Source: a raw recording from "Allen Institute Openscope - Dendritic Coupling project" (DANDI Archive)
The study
The project asks whether coupling between apical dendrites and cell bodies of cortical pyramidal neurons depends on how well visual input matches predictions. Awake head-fixed mice, free to run on a wheel, are habituated to Gabor-patch sequences and natural movies whose patterns are violated in later sessions.

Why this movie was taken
It is one excerpt of many sessions, with no violations. Female mouse 655042 (Cux2-CreERT2;Camk2a-tTA;Ai93, 98 days old), primary visual cortex. GCaMP6f in layer 2/3 pyramidal neurons brightens as calcium rises with activity. Two planes were recorded simultaneously by two-photon: left, nominal 54 µm, aimed at apical dendrites (may include upper somata); right, nominal 154 µm, aimed at cell bodies. Bright cells can ghost at the same spot in the other panel. Blank screen 0 to 9.9 s, then 'fixed' Gabor sequences to 50.1 s (four 0.3 s images, 0.3 s blank, repeating every 1.5 s). Mean running speed per 2.5 s is 13 to 50 cm/s. Motion-corrected and denoised; three 9.5 Hz frames averaged per movie frame (about 0.32 s), so single images are barely resolved. Contrast is fixed but separate per panel; scale not recorded.

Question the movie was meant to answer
What activity appears in each plane during blank screen and regular Gabor sequences, and how do the two planes compare?

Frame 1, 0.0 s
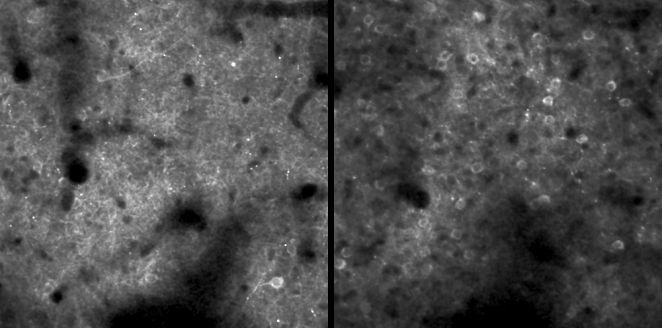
Layer 2/3 pyramidal neurons of primary visual cortex are being watched at two levels: their apical tufts near the pia and their cell bodies about 100 µm below. Bottom-up visual drive reaches these cells largely through basal and proximal dendrites, while feedback and other long-range inputs contact the tufts in layer 1. Spikes can travel back into the dendrites, and dendritic events can influence the soma, so comparing planes probes that coupling. Here the input will be a repeating, predictable Gabor sequence.

In the shallow plane, GCaMP6f fills a dense felt of fine processes with bright puncta, probably dendrites crossing the plane, some spines or axonal boutons. One cell body with a process attached shows that this plane also catches upper somata. In the deep plane, many somata appear as rings because the indicator is largely excluded from the nucleus. Blood vessels lack indicator and stay dark, and the large dark zone shared by both planes is probably the shadow of a surface vessel.

The screen is blank and the mouse is running, so any activity now would be spontaneous or linked to locomotion and arousal. A few somata outshine their neighbours, but one frame cannot separate raised calcium from high expression or better focus.

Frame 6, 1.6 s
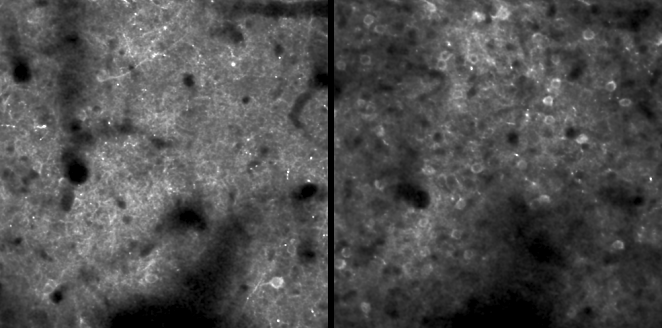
Individual neurons fire at different moments although the screen is blank, so this activity is spontaneous or tied to running, not to a Gabor image. In the deep plane, a soma near the lower edge, invisible at the start, climbs to its peak by 0.6 to 0.9 s and is fading by 1.6 s. That fast rise and slower fall suggest a brief burst of spikes followed by calcium clearance and GCaMP6f unbinding. Another soma near the top lights only at 1.6 s, while a bright ring nearby has dimmed, so its earlier brightness was at least partly calcium.

In the shallow plane, a thick segment and a row of beads on the same line brighten together by 0.6 s and fade together, probably one process weaving through the plane. The beads fit axonal boutons or a spiny dendrite. A second process brightens from 0.9 s. Neither plane brightens as a whole, and no process can be assigned to an active soma.

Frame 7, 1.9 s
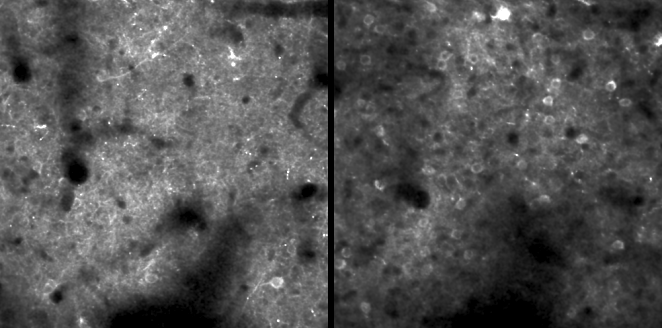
Two neurons in the deep plane fire strongly, and separate dendrites in the shallow plane brighten in the same 0.3 s, still under a blank screen. The soma near the top that was only moderately lit at 1.6 s now fills with signal and outshines everything around it, and a second flares at the right edge. Such large, fast rises suggest bursts of spikes rather than single ones, while most neighbouring somata barely change.

In the shallow plane, a barely visible process becomes a bright forked segment, and a short piece just beyond it brightens too. The fork and thickness fit a dendritic branch point, probably with other branches of the same tuft. Further pieces brighten along and beside the long oblique process. Back-propagating spikes or local dendritic spikes could both cause this. The fork has no bright match at the same spot in the deep plane, which argues against a ghost, but shared timing alone cannot link it to either soma.

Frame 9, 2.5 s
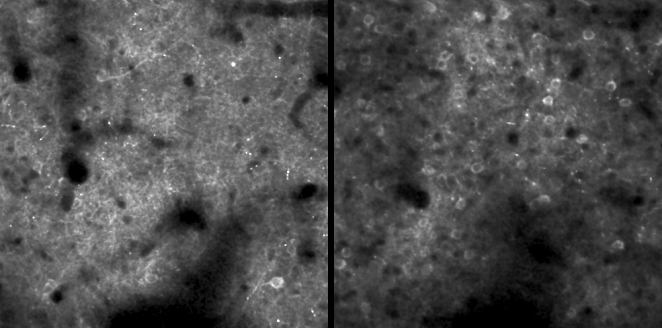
Both planes return toward baseline as calcium is cleared from the neurons and dendrites that flared at 1.9 s. In the shallow plane, the forked dendrite has lost most of its signal by 2.5 s and blends into the neuropil, and the bright piece on the long oblique process fades with it, leaving the thin shaft. The round spot just below the fork and the neighbouring vessels stay unchanged, so a focus shift is unlikely. The spot was probably not part of the event.

In the deep plane, both active somata decay over about the same 0.6 s: the one at the right edge is still clearly bright at 2.2 s and near baseline at 2.5 s, while the one near the top dims but remains a visible ring. Thin dendrites generally clear calcium quickly because they have much membrane for little volume, but here the fork falls at much the same pace as the right-edge soma, and the top soma's peak is clipped, so these frames do not show faster dendritic decay. No comparable soma flare follows, so this spontaneous or running-related activity remains sparse and brief.

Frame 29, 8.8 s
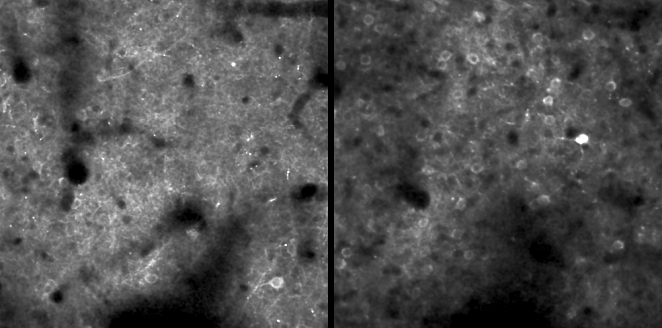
One layer 2/3 pyramidal neuron in the deep plane fires repeatedly while the screen is still blank. Its soma, beside a small vessel, first flares at 3.8 s and settles within 1 s, then saturates at 6.6 s, partly clears by 7.6 s, rebounds at 8.2 s and is bright again at 8.8 s. Each rebound implies renewed spiking, not slow decay from one burst. Thin processes attached to the soma brighten with the later bursts, probably basal dendrites carrying calcium from back-propagating spikes.

The flare at 3.8 to 4.1 s is shared: the right-edge soma active at 1.9 s brightens weakly again, and in the shallow plane a short shaft beside a small lower-left vessel, a piece at the upper edge and several pieces along the right edge light up and fade within about 0.6 s. These shallow pieces mostly lack a bright match below, so they are probably active dendrites. About two quiet seconds follow, without a single dendritic flare of that size.

By 8.8 s, short oblique segments near the right-hand vessel and above the dark shadow stand out, probably active dendrites. Any brightening at the spot above the saturated soma could be its ghost, so it is weak evidence for soma-to-dendrite coupling.

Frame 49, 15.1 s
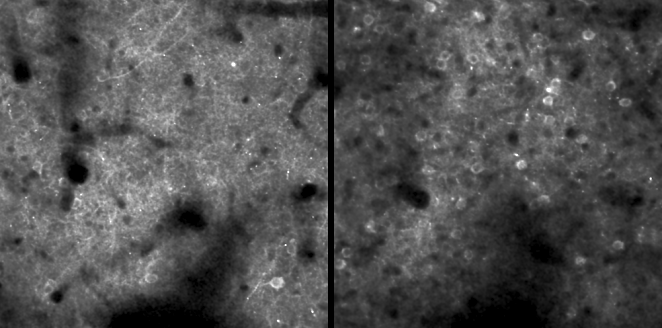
Once the Gabor sequence begins at 9.9 s, layer 2/3 answers with a brief volley and a small diffuse rise. Between 10.4 and 11.0 s about ten bodies in the deep plane brighten, most modestly and for under 1 s, while the soma that saturated before onset clears to a modest ring. The neuropil, the mesh of axons and dendrites between cells, lifts in both planes and falls back briefly at 12.9 and 14.5 s, early in a new sequence just after the blank. That is the first hint that it follows the images; in mouse V1, neuropil tracks visual stimuli more reliably than nearby somata (PMC5519560).

Later firing is sparser. At the upper edge an elongated body flares at 10.7 s and fades, and a round soma next to it dominates from 13.2 to 14.2 s, so two neighbours take turns. A neuron in the right-hand cluster brightens by 14.2 s, and another below it at 15.1 s. Similar single bursts occurred under the blank, so those may not be visual.

In the shallow plane, a compact body beside the large vessel lights from 10.7 s and has largely cleared by 12.0 s, probably an upper soma or thick dendrite. It has no bright match below, so a ghost is unlikely.

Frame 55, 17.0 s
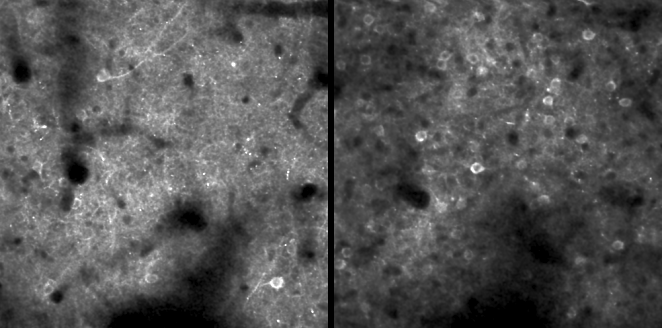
One layer 2/3 neuron in the shallow plane fires strongly, and its soma and dendrite light up together. The long oblique process seen earlier brightens at 15.4 s with the ring at its end; both saturate by 15.8 s and mostly clear by 16.4 s. That marks the process as probably the dendrite of an upper soma, not an axon. The distal dendrite dims before the soma, as expected for a thin compartment, although clipping limits the comparison. Back-propagating spikes are the likely cause, but 0.3 s frames cannot show which compartment led.

In the deep plane, two widely separated somata flare at 15.4 to 15.8 s and fade by 16.1 s. A central soma follows at 16.4 s and another near the large vessel at 16.7 s. By 17.0 s the familiar upper soma in the shallow plane brightens too. Such turnover could reflect tuning to different Gabors, yet the 15.4 s cells have not flared again one cycle later, so image locking remains unproven.

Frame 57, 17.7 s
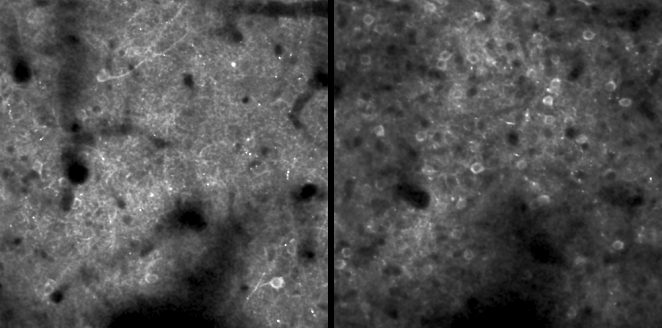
The neurons that fired over the last second are clearing calcium, and no comparable wave of bursts replaces them. In the deep plane, the central soma and the one above the large vessel fall sharply by 17.3 s, leaving only dim rings, so both bursts were brief. One soma left of that pair rises from a faint ring to a modest signal at 17.7 s, the only obvious new somatic event here.

In the shallow plane, the upper soma that brightened at 17.0 s has lost most of that rise by 17.3 s and is back to its usual brightness by 17.7 s, with its dendrite still visible. This cell is always bright, so its lasting glow reflects baseline indicator signal, not continued spiking, and its decline is about as fast as that of the deep somata. A short bright piece above the dark vessel on the left disappears by 17.3 s, probably a local dendritic or axonal transient.

The diffuse neuropil signal also falls in both planes at 17.3 s. The blank between sequences comes at about 17.1 to 17.4 s, so lost visual drive probably contributes to the decline, although one cycle cannot separate that from bursts ending on their own.

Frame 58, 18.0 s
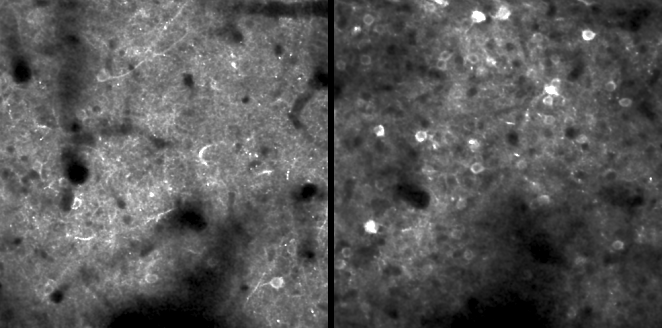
A group of layer 2/3 neurons fires together, ending the lull and making this the broadest synchronous event so far. In the deep plane, at least a dozen scattered somata brighten within one 0.3 s frame, most of them strongly. One left of the vessel-free shadow goes from almost invisible to saturated, and the soma already rising at 17.7 s becomes bright too. Other rings among them and the nearby vessels hold steady, so this is spiking in a subset, not a focus shift or global gain change.

In the same frame, several separate dendritic pieces in the shallow plane light up: a curved segment near the centre, short oblique lengths and a small body beside the large vessel. The curved segment has no bright match below, so it is not a ghost. Widespread somatic firing makes back-propagating spikes a likely cause, but no segment can be traced to a soma.

A Gabor image probably recruited shared input, since this falls mid-sequence, about 0.6 s after the blank, near the phase at which the central soma and others began firing at 16.4 s. A running or arousal fluctuation could add to it, because most cycles have not recruited so many cells.

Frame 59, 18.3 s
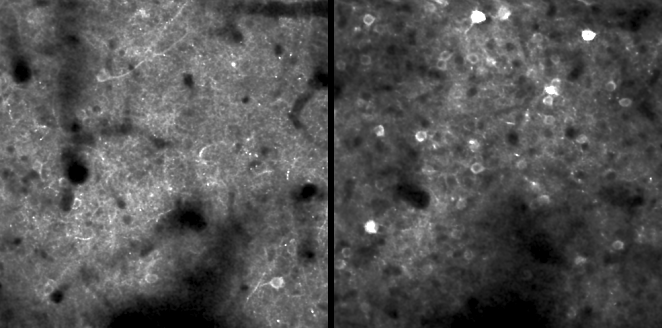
The synchronous event is breaking up: the active dendrites lose calcium together, while the somata split into those starting to fade and those still rising or holding. In the shallow plane, the curved segment, the oblique length beside the dark vessel, the short lower piece and the small body all dim within one 0.3 s frame without vanishing; the curved segment has lost a little under half its rise. Vessels and the familiar upper soma hold steady, so this is probably calcium clearance after one brief event rather than a focus shift.

In the deep plane, three somata left of centre dim, one clearly and two only slightly, but the one at the upper right and the brightest at the top strengthen, the latter with a short process now visible below it, probably a proximal dendrite. These last cells probably kept spiking. The soma left of the shadow stays saturated, so its course is hidden.

Gabor images are still on, so the fading cannot come from the blank. Either image-specific drive ended, or the bursts simply stopped.

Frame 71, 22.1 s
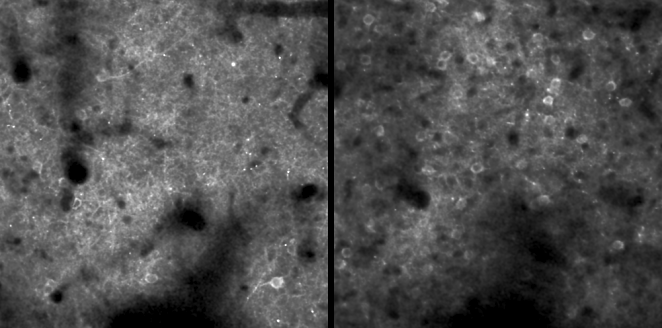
The synchronous event ends, but a few of its neurons fire again about one Gabor cycle later. In the deep plane, most somata clear to rings by 18.9 s, and the saturated one left of the shadow is nearly a dim ring by 19.5 s. The soma well to the left, above the large vessel, had almost cleared by 18.6 s, yet brightens again at 19.2 and 19.9 s. The brightest soma near the top dips at 19.2 s, recovers at 19.9 s and fades after 20.2 s. These rebounds imply renewed spiking, not slow clearance. In the shallow plane, the curved dendrite is gone by 18.9 s and does not return with them.

Other activity comes from single cells. A central ring brightens at 19.5 s, then a ring near the top and an elongated body at the upper edge at 21.4 s. In the shallow plane, a compact body beside the large vessel flares only around 20.2 s, with no bright match below, probably an upper soma or thick dendrite.

The repeat is partial: most of the group, including its strongest members, stays silent at the same sequence phase at 19.5 and 21.0 s. If an image drives these neurons, each answers only on some cycles, perhaps gated by running, arousal or ongoing network activity.

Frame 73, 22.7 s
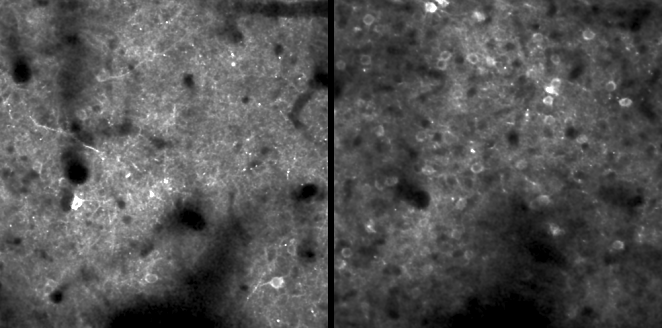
Another small set of layer 2/3 neurons starts firing together, with strong calcium rises in both planes. In the shallow plane, an upper soma beside the vessel on the left goes from a dim ring to bright at 22.4 s and saturated at 22.7 s, and a thin process leaving it becomes clearer. In step with it, a long oblique dendrite brightens on both sides of a vessel shadow. The aligned pieces are probably one branch, but no visible link joins it to this soma, so back-propagating spikes from another cell or a local dendritic event are both possible.

In the deep plane, a soma at the upper edge and one in the right-hand cluster flare at 22.4 s and remain bright at 22.7 s, suggesting sustained spiking. The active shallow soma and dendrite have no bright match there, so they are not ghosts.

Onset falls about 0.5 s into the sequence, near the phase of the 18.0 s event. Intermittent visual recruitment is therefore possible, but two such events do not establish it.

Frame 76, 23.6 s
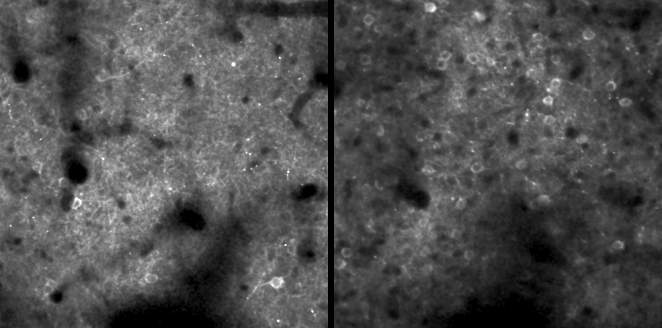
The neurons and dendrites that fired together are clearing calcium, and both planes return to a quiet state by 23.3 to 23.6 s. In the shallow plane, the long oblique dendrite has lost about a third of its signal by 23.0 s and is nearly gone at 23.3 s, while the upper soma beside the vessel falls from saturated to a clear ring that lasts to 23.6 s. Two compact bodies near the large vessel, probably dendritic pieces cut in cross-section, also fade by 23.3 s. Nearby beads and the familiar upper soma hold steady, which argues against a focus shift.

In the deep plane, the right-hand cluster soma and the elongated body at the upper edge drop by 23.0 s, but the round soma beside that body only then reaches saturation and fades more slowly, probably after longer spiking.

The decline begins by 23.0 s, before the blank at about 23.1 to 23.4 s, so loss of the image did not start it. Most of the dendritic signal and the diffuse neuropil signal fall across the blank, however, so the missing image may hasten it. No comparable burst follows as the next sequence begins.

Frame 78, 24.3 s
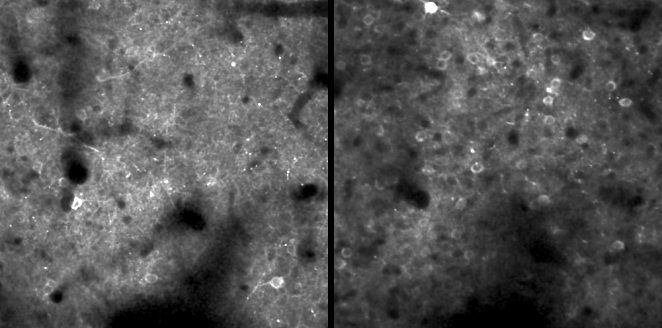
A small set of layer 2/3 neurons fires again, including cells that were active one Gabor cycle earlier. In the deep plane, a central ring and a compact body in the right-hand cluster flare by 24.0 s and are already clearing at 24.3 s, suggesting brief bursts. A spot just above the central ring brightens too, but it also lit at 22.4 to 22.7 s when the ring did not, so it is probably not that cell's dendrite. The round soma at the upper edge instead climbs to saturation by 24.3 s, with a thin process now visible, so its spiking probably continues.

In the shallow plane, the long oblique dendrite starts to rise at 24.0 s and peaks at 24.3 s, when the upper soma beside the vessel has only begun to brighten. Their pairing at 22.4 to 22.7 s returns, but the dendrite now leads by about one frame, which fits shared input to separate cells at least as well as one neuron.

The return comes about 1.5 s later, 0.6 to 0.9 s into the sequence, the best hint so far of image-locked firing. Two consecutive cycles still cannot exclude running or chance.

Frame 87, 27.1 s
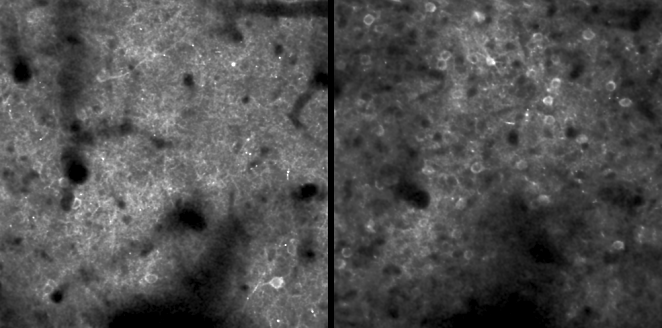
A different layer 2/3 neuron now dominates the deep plane, while the cells active at 24.3 s clear. A soma near the top, already rising at 24.3 s, is saturated by 24.9 to 25.2 s, with several attached processes lit, probably proximal dendrites carrying calcium from back-propagating spikes. Those processes have largely cleared by 25.8 s, but the soma stays near saturation through 26.5 s, across blanks, and fades by 27.1 s, as expected after a large burst or prolonged spiking. The patch lit at its matching spot in the shallow plane is probably a ghost, not tuft activity. Elsewhere, a few single somata flare briefly.

In the shallow plane, the long oblique dendrite has halved by 24.6 s and is nearly gone by 24.9 s. The upper soma beside the vessel dims with it, then flares again at 25.2 s without the dendrite. That separation makes it less likely that the two belong to one cell, unless back-propagation failed. Short pieces nearer the large vessel light at 24.9 to 25.2 s instead.

At 25.8 and 27.1 s, near the earlier sequence phase, the soma, the dendrite, the central ring and the cluster body show no clear burst, so any image-linked response in these cells is intermittent.

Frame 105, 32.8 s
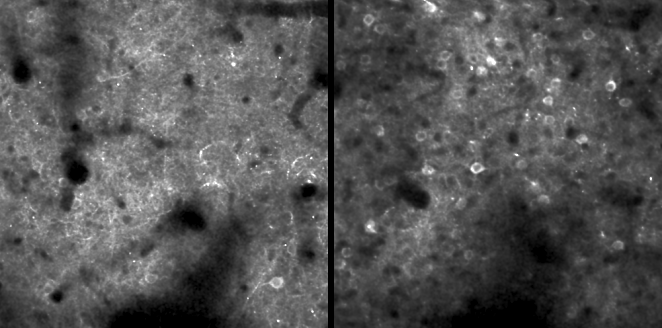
Layer 2/3 produces a deep-plane volley, then scattered single cells, and at 32.8 s a cluster of dendrites lights up. At 27.4 to 27.7 s about ten somata brighten, including saturated ones at the upper left and left edge, with the central ring; few shallow pieces join. This volley starts late in a sequence, about 1.0 s in. The soma near the top refires with it and is near saturation through 29.3 s. A soma near the right of the shadow flares at 30.6 s. A lower-left soma is bright at 29.9 s, dim at 30.9 s and bright again at 31.8 s, implying renewed spiking.

At 32.8 s, curved pieces right of centre and toward the right edge stand out in the shallow plane where they were silent at 32.5 s. The most central arc has the place and shape of the curved dendrite active at 18.0 s, so it is probably the same branch. The others could be more of its tuft or other cells' dendrites, carrying back-propagating spikes or local dendritic events. They have no matching bright pattern below, so ghosting is unlikely.

In the same frame about a dozen deep somata brighten, suggesting shared recruitment. This falls about 0.4 s into a sequence, close to the phase at 18.0 s.

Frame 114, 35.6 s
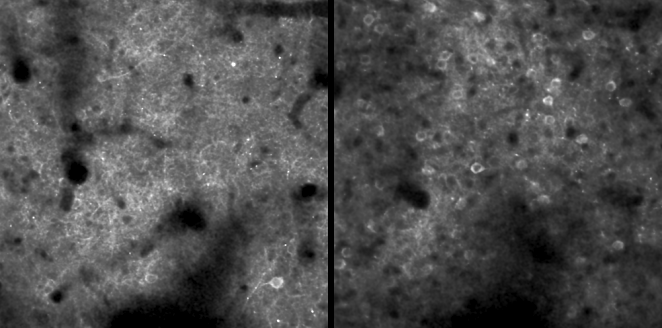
The shared burst peaks, and the dendrites clear well before the most active somata. In the deep plane, the central ring and the lower-left soma saturate by 33.1 to 33.4 s, the former with short processes lit, probably proximal dendrites carrying back-propagating spikes; the upper-right soma joins only at 33.4 s. In the shallow plane, the central arc peaks at 33.1 s and has lost more than half its signal by 33.4 s, while the group toward the right edge holds and a new piece lights near the upper right. These different courses make several cells' dendrites, or separate local events, likelier than one tuft firing in unison. Nearly all have gone by 34.0 s.

The central soma eases slightly at 34.0 s and rebrightens at 34.4 to 34.7 s, as do a ring to its left, the upper-right soma weakly and, most clearly, the round upper-edge soma. That implies renewed spiking, without a matching dendritic cluster. The repeat, one cycle later at a similar phase, fits image-linked drive but does not prove it for these cells. By 35.6 s these somata are largely back to rings.

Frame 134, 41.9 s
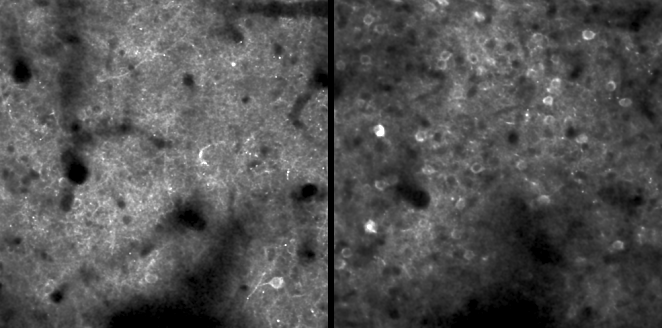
Layer 2/3 fires in small, staggered groups, and by 41.9 s a familiar dendrite is active again. In the deep plane, a ring above the large vessel flares weakly at 35.9 s, and the central ring and a soma near the top brighten at 37.5 s. An elongated body at the upper edge lights by 38.5 to 38.8 s; the upper-right soma and a ring near the centre follow at 39.1 s, the former peaking at 39.4 s. At 41.0 s a neighbouring upper-edge body, a soma beside the shadow and the lower-left soma are bright. The lower-left cell dips at 41.6 s and rises again at 41.9 s, so it spikes anew after the blank. Left of the vessel, another soma goes from faint to nearly saturated within that one frame.

In the shallow plane, the curved central dendrite lights at 41.9 s. No bright match lies below it, so it is not a ghost; back-propagating spikes or a local dendritic event could drive it. Its place and shape match the branch active at 18.0 and 32.8 to 33.4 s. All three onsets fall about 0.4 to 0.6 s into a sequence, but it stayed silent in most cycles, so an image-linked response must be intermittent.

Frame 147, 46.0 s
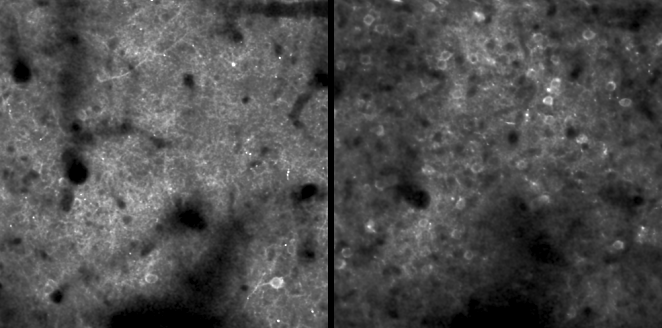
The burst that began near 41.9 s ends with one more layer 2/3 neuron firing, a smaller group answers at 43.5 s, and both planes then become quieter. In the deep plane, a central soma starts to rise at 42.2 s, saturates at 42.6 s, drops to a bright ring at 42.9 to 43.2 s and is near baseline by 44.1 s, as expected after a brief, strong burst. The soma left of the vessel and the lower-left one largely clear by 43.2 s. At 43.5 s the upper-right soma and the elongated body at the upper edge flare together, and in the shallow plane a short bright piece appears where the forked dendrite lit at 1.9 s, probably the same branch. All fade within about 0.6 s. By 45.4 to 45.7 s a small body in the right-hand cluster and the lower-left soma brighten modestly.

The curved dendrite dims at 42.2 s and has vanished by 42.6 s. The central soma was still a dim ring when that dendrite appeared, so its burst is an unlikely source.

The 43.5 s group falls about 0.6 s into its sequence, but neither the central soma at 44.1 s nor the curved dendrite at 44.8 s returns. Each cell, if image-driven, answers only on some cycles.

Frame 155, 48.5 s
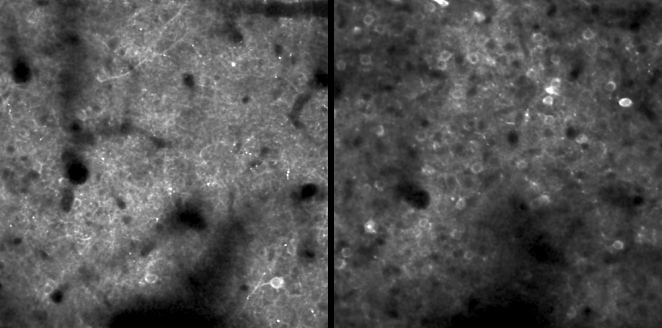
A small group of layer 2/3 neurons fires together after a lull, with dendrites lighting in the same step. In the deep plane, a few single bodies flare at 46.3 s, including one at the upper edge, while the right-hand cluster body is already fading after 45.7 s. Little follows until 47.9 s, when a soma toward the right edge, the elongated body at the upper edge and a cell beside the steadily bright ring in the right-hand cluster all rise sharply within one frame, peaking at 48.2 s. The right-edge soma is not the upper-right cell active at 43.5 s, which stays silent. A ring to the left flares and largely fades by 48.5 s, and the lower-left soma rises late, at 48.5 s.

In the shallow plane, a long oblique dendrite near the top brightens at 47.9 to 48.2 s and has dimmed by 48.5 s, before most active somata clear. Back-propagating spikes would fit, but no source soma can be traced.

The group starts about 0.5 s into a sequence, the phase at which many earlier bursts began, after silence there one cycle earlier. That favours intermittent visual drive, though shared running or arousal input may decide which cycles succeed.

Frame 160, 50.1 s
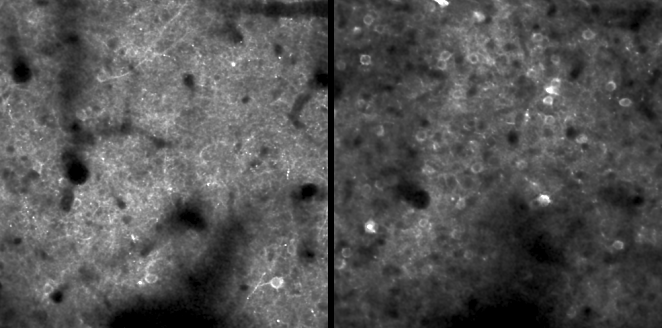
Layer 2/3 neurons from the previous burst clear calcium over the blank, then a partly overlapping group fires together at 49.5 s. In the deep plane, the lower-left soma falls nearly to a ring by 49.2 s and then saturates within one frame, so this is renewed spiking. The cell beside the steady ring in the right-hand cluster does the same, and the elongated upper-edge body rebounds over 49.5 to 49.8 s. New cells join: one at upper left, rings left of centre, then a soma at the shadow's edge, bright only at 50.1 s. The right-edge soma keeps fading.

In the shallow plane, the curved central dendrite lights at 49.5 s, dims at 49.8 s and is weak by 50.1 s, with no bright match below. It is probably the branch seen at 18.0, 32.8 to 33.4 and 41.9 s, and all four onsets fall about 0.4 to 0.6 s into a sequence. That strengthens the case for image-linked dendritic drive, although most cycles passed without it and running could still set which ones succeed. Activity remains sparse in both planes, yet their larger group events now repeatedly start in the same frame, even though no dendrite can be traced to a deep soma.

